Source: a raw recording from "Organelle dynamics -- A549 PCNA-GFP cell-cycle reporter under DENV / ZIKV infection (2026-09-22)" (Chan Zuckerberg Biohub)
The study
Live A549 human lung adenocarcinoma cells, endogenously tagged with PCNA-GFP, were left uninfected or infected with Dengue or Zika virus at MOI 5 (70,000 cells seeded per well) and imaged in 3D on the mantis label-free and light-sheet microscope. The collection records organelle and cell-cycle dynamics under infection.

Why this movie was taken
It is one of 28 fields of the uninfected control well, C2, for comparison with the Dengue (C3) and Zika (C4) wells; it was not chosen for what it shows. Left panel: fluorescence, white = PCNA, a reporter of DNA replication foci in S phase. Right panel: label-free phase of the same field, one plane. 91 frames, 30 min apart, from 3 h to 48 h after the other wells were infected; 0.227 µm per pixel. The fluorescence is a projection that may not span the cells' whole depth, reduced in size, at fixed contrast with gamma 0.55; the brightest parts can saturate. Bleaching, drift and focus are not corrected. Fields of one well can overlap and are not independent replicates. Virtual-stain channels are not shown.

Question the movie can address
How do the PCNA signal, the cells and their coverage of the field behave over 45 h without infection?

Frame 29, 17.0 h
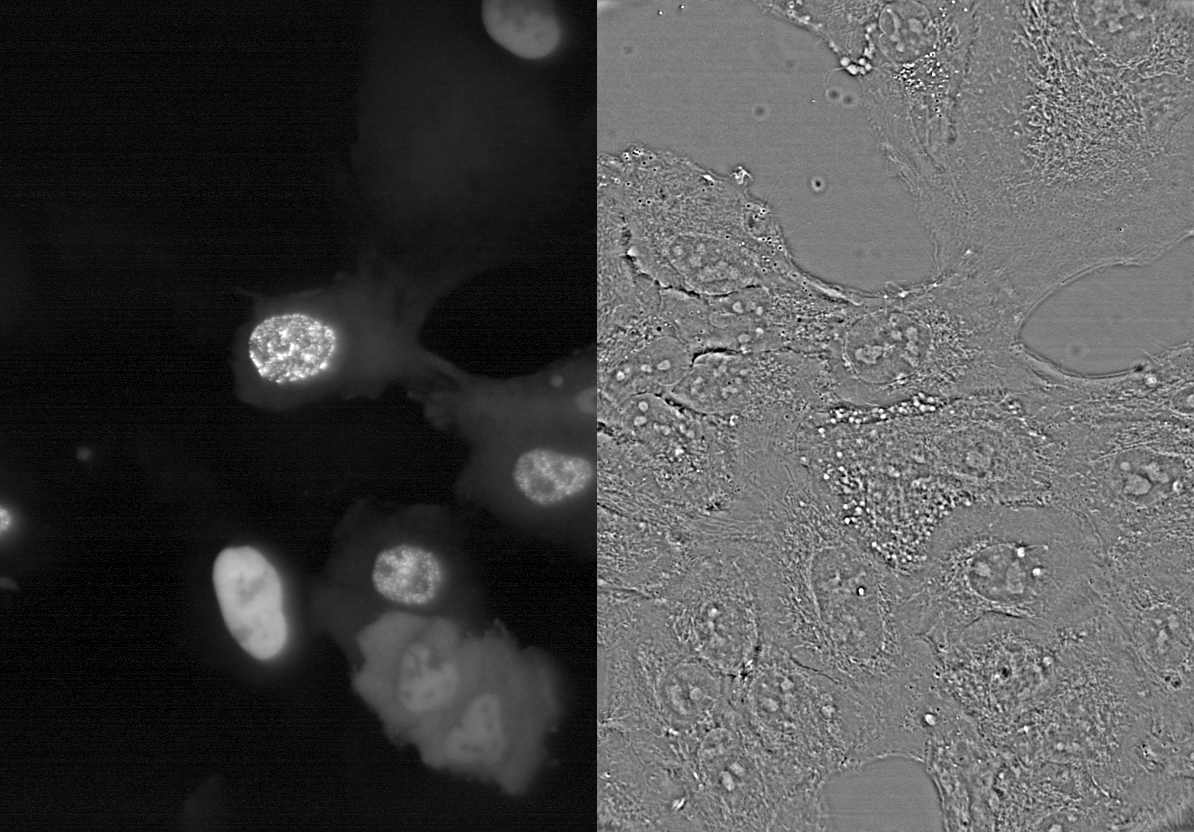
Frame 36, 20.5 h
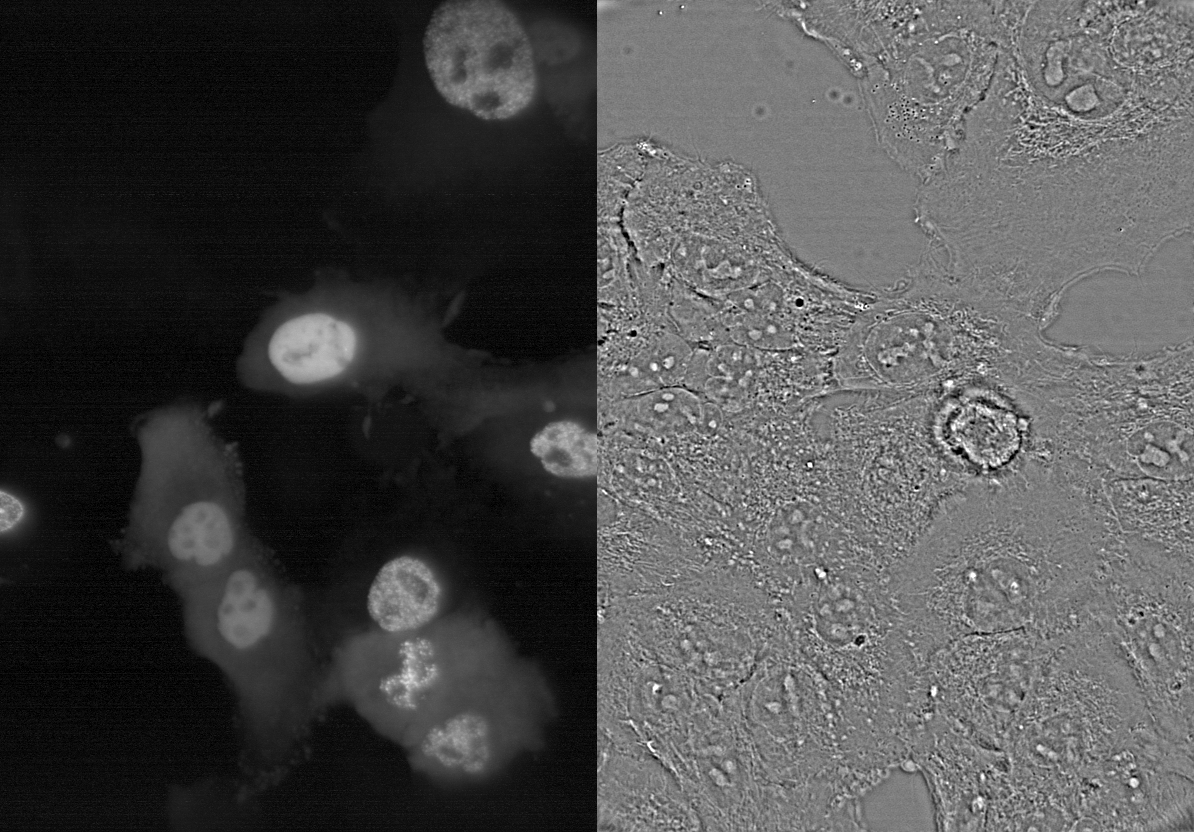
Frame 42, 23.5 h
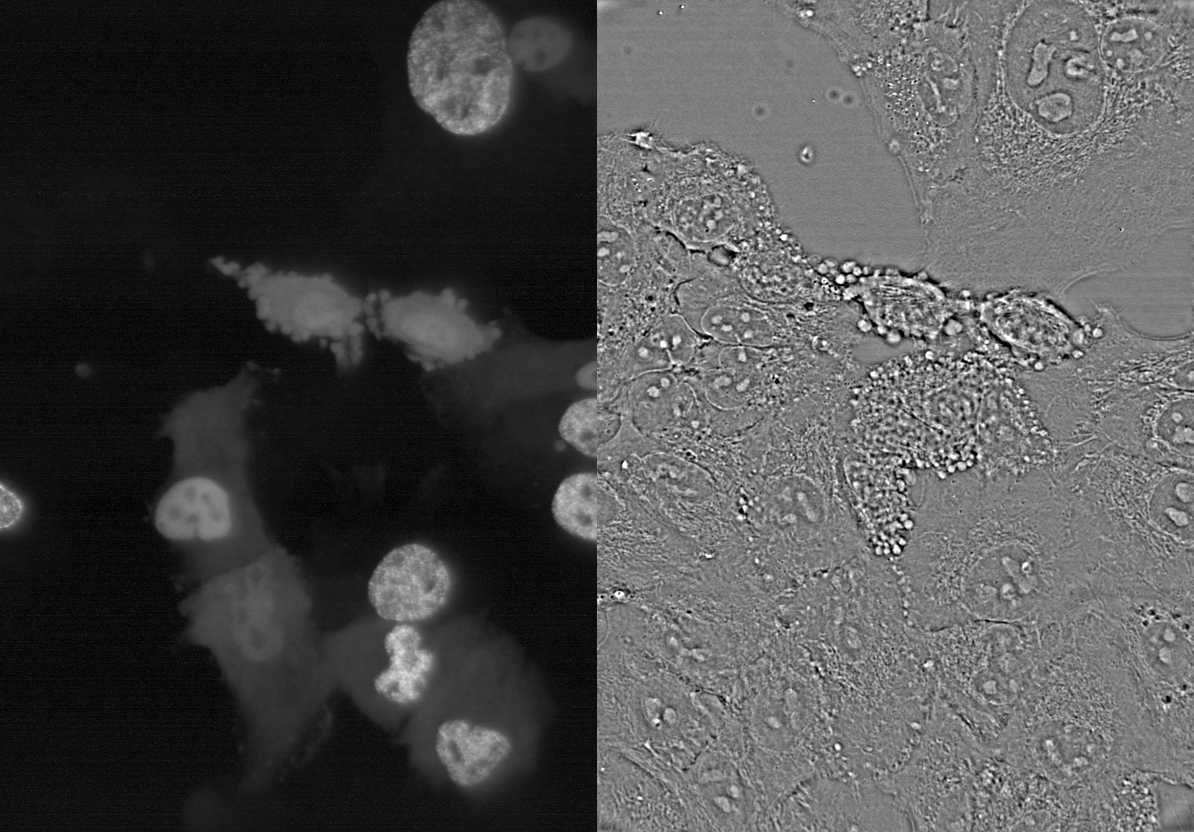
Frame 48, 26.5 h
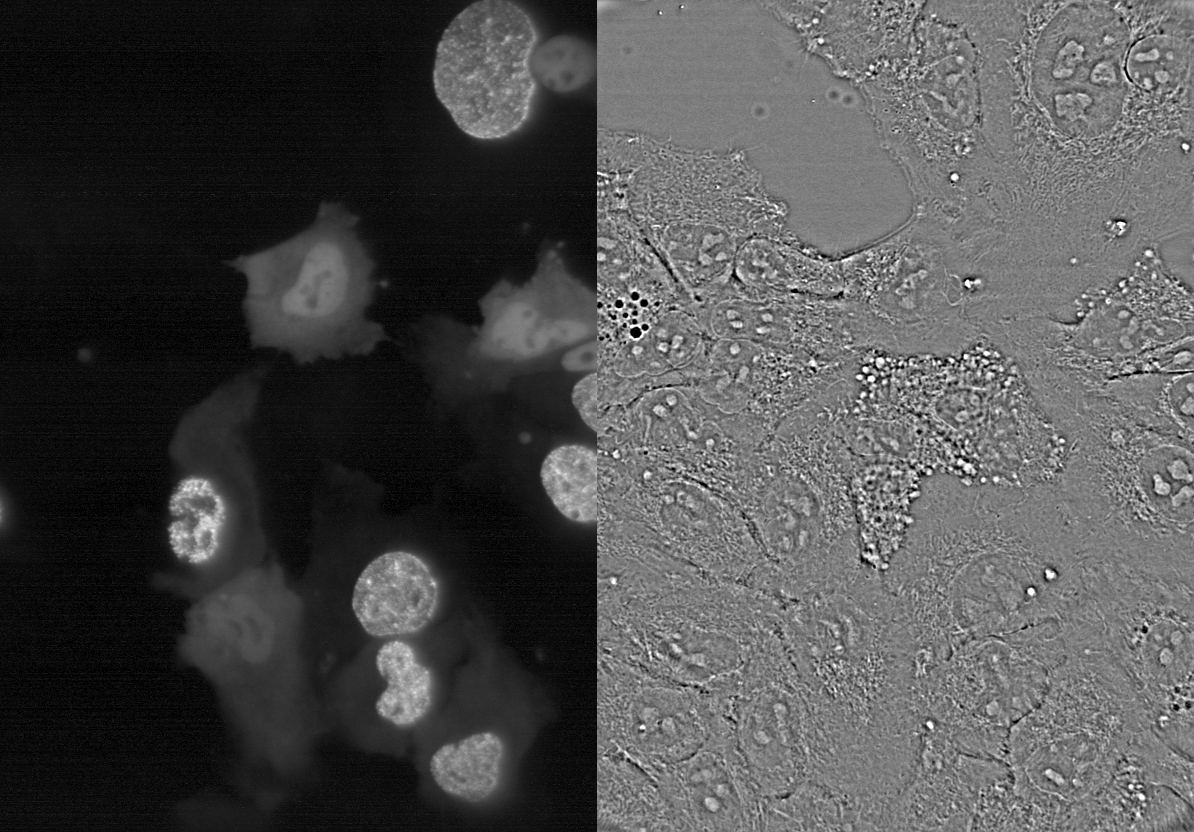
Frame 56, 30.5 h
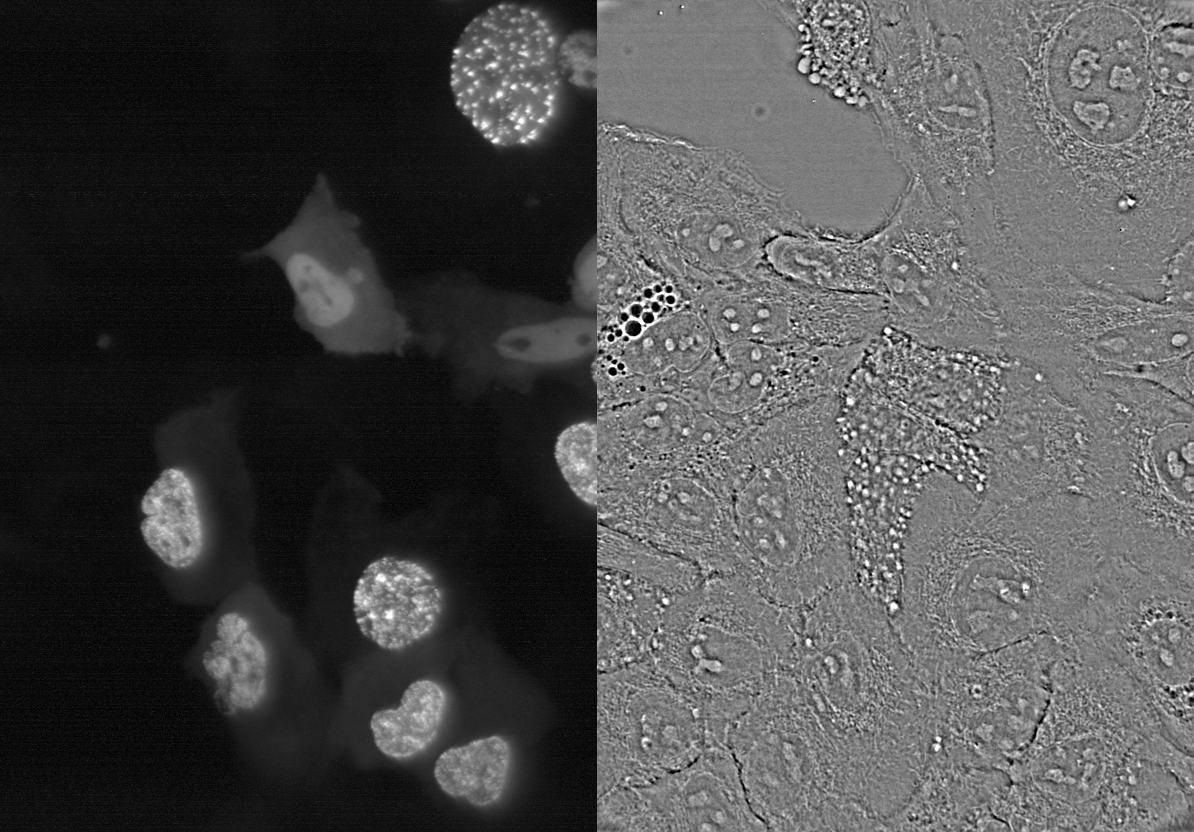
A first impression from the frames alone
An interphase nucleus loses, regains and again loses PCNA, then starts S phase late. Seen: the smooth nuclear pool present at 22.0 h is nearly level with the cytoplasm at 23.5 h, partly back at 24.5 h and level again at 26.0-27.0 h. The cell never rounds. Foci then appear in a lobed nucleus by 28.5 h, about 2.5 h after her sister entered S. Inference: repeated envelope rupture with slow repair, or episodic failure of import or retention. Foci forming while the cytoplasm is still PCNA-rich suggest that loading on chromatin does not need a fully restored nuclear pool. This happened without virus, so PCNA leakage alone cannot be read as an infection effect in the sister wells.

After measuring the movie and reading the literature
An uninfected nucleus twice leaks PCNA before replication
In an uninfected culture, one cell's nucleus twice lost much of its replication protein PCNA to the cytoplasm within about four hours, without dividing, then copied its DNA and divided; this most resembles the known repeated tearing and resealing of the nuclear envelope, which was not itself imaged.

A549 cells keep PCNA mostly in the nucleus between divisions. In this uninfected field, one daughter cell lost that confinement twice (one cell, two drops). About 4.5 h after birth its compact nucleus put out a small bud, and by the next frame PCNA had spread into the cytoplasm: nuclear level fell from 0.264 to 0.153 and then 0.123, its ratio to cytoplasm from 7.2 to 1.9. Over 1.5 h PCNA partly returned (3.5), then left again by 26.0 h (1.5). The cell stayed flat with nucleoli in place, so this was not mitosis. The nucleus became lobed, with ring-like protrusions.

Could the display have produced this? The fluorescence is a projection of unknown depth. Against an artefact, the cytoplasm brightened as the nucleus dimmed, a polygon holding most of the cell lost only 4-5%, and the sister did not dim at the first drop. Against strict conservation, the upper cell alone recovers only 63% and 46% of the lost signal, and the total drifts over hours. The 3D stack is needed to close this.

The best explanation is two ruptures of the nuclear envelope with slow, partial repair. That cause is inferred: no envelope or import marker was imaged, and failed import or retention fits the abruptness and budding less well but is not excluded.

The cell then replicated. Foci appeared at 27.5 h, 2.5 h after the sister, and it divided at the end of the movie. The leaks cannot be blamed for lateness: of four other sister pairs followed by eye, two differ by about 1 h and two, without an evident leak, by at least 3 h. Nor is PCNA-rich cytoplasm at the start of S phase special; a pair with no leak seen shows it too. Nuclear PCNA had begun to rise before the foci, so chromatin loading did not start the recovery.

One similar single drop was found in three other control fields, in a lobed nucleus; its surroundings also lost signal and the movie ends before recovery, so it is weaker. None was recognised in one Dengue and one Zika field, where dying cells obscure the search. What remains useful is a caution: loss of nuclear PCNA can occur without virus.

Repetitive ruptures with slow recovery and continued division are known from lamin-deficient cells with an NLS reporter (PMC4962089). New here is only the endogenous PCNA readout, with foci after the leak, in one unperturbed A549 cell.

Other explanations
1. Nucleus leaving the projected depth or focus (about 5%). Against: cytoplasm brightens as the nucleus dims, most-of-cell total -4 to -5%, sister not dimmed at the first drop, outline and nucleoli still visible. For: total drifts over hours and the projection's depth is unknown; the 3D stack would settle it.
2. Mitosis, abortive mitosis or slippage (about 3%). Against: flat cell, nucleoli present, 4.5 h after division, S phase follows; mitoses found by the same detector round up and give two cells.
3. Import, export or retention failure with an intact envelope (about 11%). For: no NLS reporter. Against: abrupt, twice, first drop coincident with budding and collapse of the nuclear outline, in one cell while its sister is normal.
4. Overlap, bleaching or illumination change (about 1%). Against: the sister does not dim at the first drop, no intruder in phase.
5. For the late S entry: ordinary sister difference suffices.

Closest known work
Nearest: PMC4962089 (opened, passages): spontaneous, repetitive interphase nuclear ruptures with an NLS reporter; mean recovery half-time 54 min with fast (13 min) and slow (67 min) classes, slower in repeat-rupturing nuclei, nuclear contraction after severe events, cells dividing even after repetitive rupture. Same: repeated loss, slow recovery, distortion, continued division. Differs: lamin A/C-deficient MEF and HT1080 cells, NLS reporter; no PCNA or S-entry readout in the passages seen.
PMC12669966 (opened, passages): NLS-GFP time-lapse of ruptures at blebs; DNA damage follows blebbing, not rupture; no PCNA or A549 passage seen.
PMC10329659 (opened, passages): cell-cycle stage and envelope repair after mechanical stress, FUCCI.
PMC10933478 (opened, passages): rupture reporters in a U2OS screen; soluble proteins mislocalise on rupture.
PMC11445188 (opened, passages): imaging method for early rupture.
Abstract only: PMC8657813, PMC8928808, PMC7529418. PMC3342955 (a lead from memory on ruptures in cancer cells) and PMC6683732 are not in the open collection.
Left as new: only the reporter (endogenous PCNA) and its replication foci after the leak, in one unperturbed A549 cell.

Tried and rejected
- Drop detector on six movies. The stricter pass (68%) found the first drop and the field_C_2_0090 event; the looser pass (80%) found the second drop. Other hits, seen as strips, were judged mitoses, ends of S phase, moving cell edges, nuclei leaving the field, or dead or floating cells. Dim, touching or edge nuclei are missed, so 2 cells in 4 control fields (about 25 segmented nuclei per frame in all) is a minimum; no rate and no infected/control comparison is given.
- Fixed-position cytoplasm ratios in a check were noisy and agree less well (7.6 or 6.1 to 2.7 or 2.4 at the first drop; 5.4 or 6.7 to 1.9 or 2.3 at the second); replaced by whole-body pixels in a check, same direction.
- Rupture delays S entry: unsupported. Foci in PCNA-rich cytoplasm as peculiar: rejected.
- The last search (PCNA foci during rupture) was refused at the limit, so absence from print of the PCNA detail is weakly tested.
- Not possible here: 3D stack, envelope/NLS marker, faster sampling.

